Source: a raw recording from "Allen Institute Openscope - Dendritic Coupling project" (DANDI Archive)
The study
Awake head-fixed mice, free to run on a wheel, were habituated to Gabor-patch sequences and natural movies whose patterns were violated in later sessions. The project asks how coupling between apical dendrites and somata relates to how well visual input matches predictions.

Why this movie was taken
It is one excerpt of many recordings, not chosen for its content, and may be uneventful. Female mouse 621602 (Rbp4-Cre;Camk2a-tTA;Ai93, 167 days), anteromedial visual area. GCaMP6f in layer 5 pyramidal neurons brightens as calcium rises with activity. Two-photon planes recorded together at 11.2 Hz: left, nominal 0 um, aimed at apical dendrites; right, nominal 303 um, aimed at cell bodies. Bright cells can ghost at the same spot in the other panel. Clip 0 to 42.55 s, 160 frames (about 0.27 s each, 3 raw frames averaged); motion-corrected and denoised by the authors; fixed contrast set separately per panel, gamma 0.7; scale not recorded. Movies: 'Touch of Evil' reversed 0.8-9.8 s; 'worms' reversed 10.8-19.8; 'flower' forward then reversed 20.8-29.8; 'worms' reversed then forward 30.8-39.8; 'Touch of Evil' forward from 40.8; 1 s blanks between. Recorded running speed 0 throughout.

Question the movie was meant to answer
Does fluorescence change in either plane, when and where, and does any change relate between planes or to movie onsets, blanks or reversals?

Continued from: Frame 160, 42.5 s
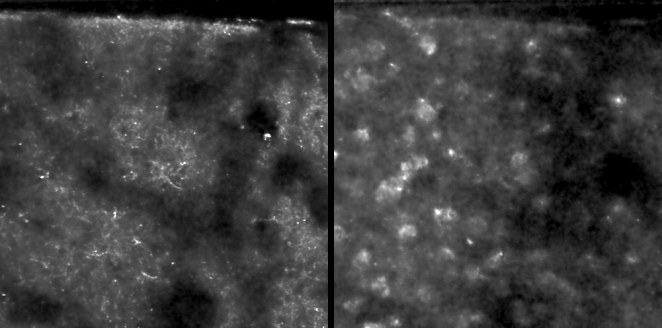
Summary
Layer 5 pyramidal neurons combine input to their somata with feedback to their apical tufts. GCaMP6f reports calcium from spikes and dendritic events. Here activity was sparse. One soma was recovering from a transient as the clip began (0–0.8 s). Single neurons or small groups then fired brief bursts, usually fading within about a second, at 2.9, 19.5, 20.3, 23.5, 31.3, 34.8 and 42.0 s, among others.

Shared events were rare. The same scattered apical branches flared at 15.5 and 24.1 s, each time with the same slender deep soma; at least five other somata joined at 24.1 s. At 39.3 s several somata fired, that soma among them, and two of the same branches rose weakly. Neighbours in the diagonal cluster fired at different times (31.3–33.5 s), which suggests separate inputs.

Diffuse background also fell and recovered over seconds, by nearly the same amount in both planes and in vessel shadows as in bright tissue. It therefore looks like uniform added light and should not be read as neuropil activity. The mouse stayed still, so running explains none of the changes.

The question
Fluorescence clearly changes in both planes. They are related through one recurring pair: a set of six scattered apical segments followed one deep soma (correlation about 0.8), including a double peak at 14.5 and 15.5 s, the large event at 24.1 s and a weak one at 39.3 s. Those branches do not lie over the soma, so ghosting does not explain the match. No trunk is visible and 0.27 s frames cannot order soma and tuft, so one shared neuron is likely but unproven. Several other matching spots are probably ghosts.

No onset, blank or likely midpoint reversal recruited a consistent response. A small staggered group fired 0.5–1 s after the 30.8 s onset, but other onsets lacked a comparable group. Blank activity at 20.3, 30.0 and 40.4 s involved few cells, and the largest events fell within or near the end of movies. Single presentations cannot exclude responses to particular passages.

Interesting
Tuft recruitment appears graded with the candidate parent's somatic signal. No branch rose clearly at 3.2 s and one rose weakly near its small 7.0 s transient. Two rose at 39.3 s, a few at 14.5 s, and all six at 15.5 and 24.1 s. In primary visual cortex, tuft transients are highly coupled to the soma but occur at about 60% of its rate (PMC6974354), consistent with weaker bursts failing to reach the tuft. Confidence is moderate for the pairing, low for the grading. Tracing the trunk in a volume and faster imaging would test both.

Two of the same segments brightened sharply in the final frame without a clear somatic rise. A tuft event leading its soma, another parent, or slight focus drift could explain this. Confidence is low; the next second of the recording would help.

Four somata, including the candidate parent, fired near both 14.5 and 39.3 s, at different points of two 'worms' presentations. They may form a co-active group that is not tied to one passage. Confidence is low; repeated presentations would test this.

The background has lows near 9, 14 and 38.5 s, shared by both planes and without a consistent link to movie transitions; another session of this mouse lacks swings this large. Scattered fluorescence, stray light or a detector offset could produce it. Recording with the laser blocked would separate them.

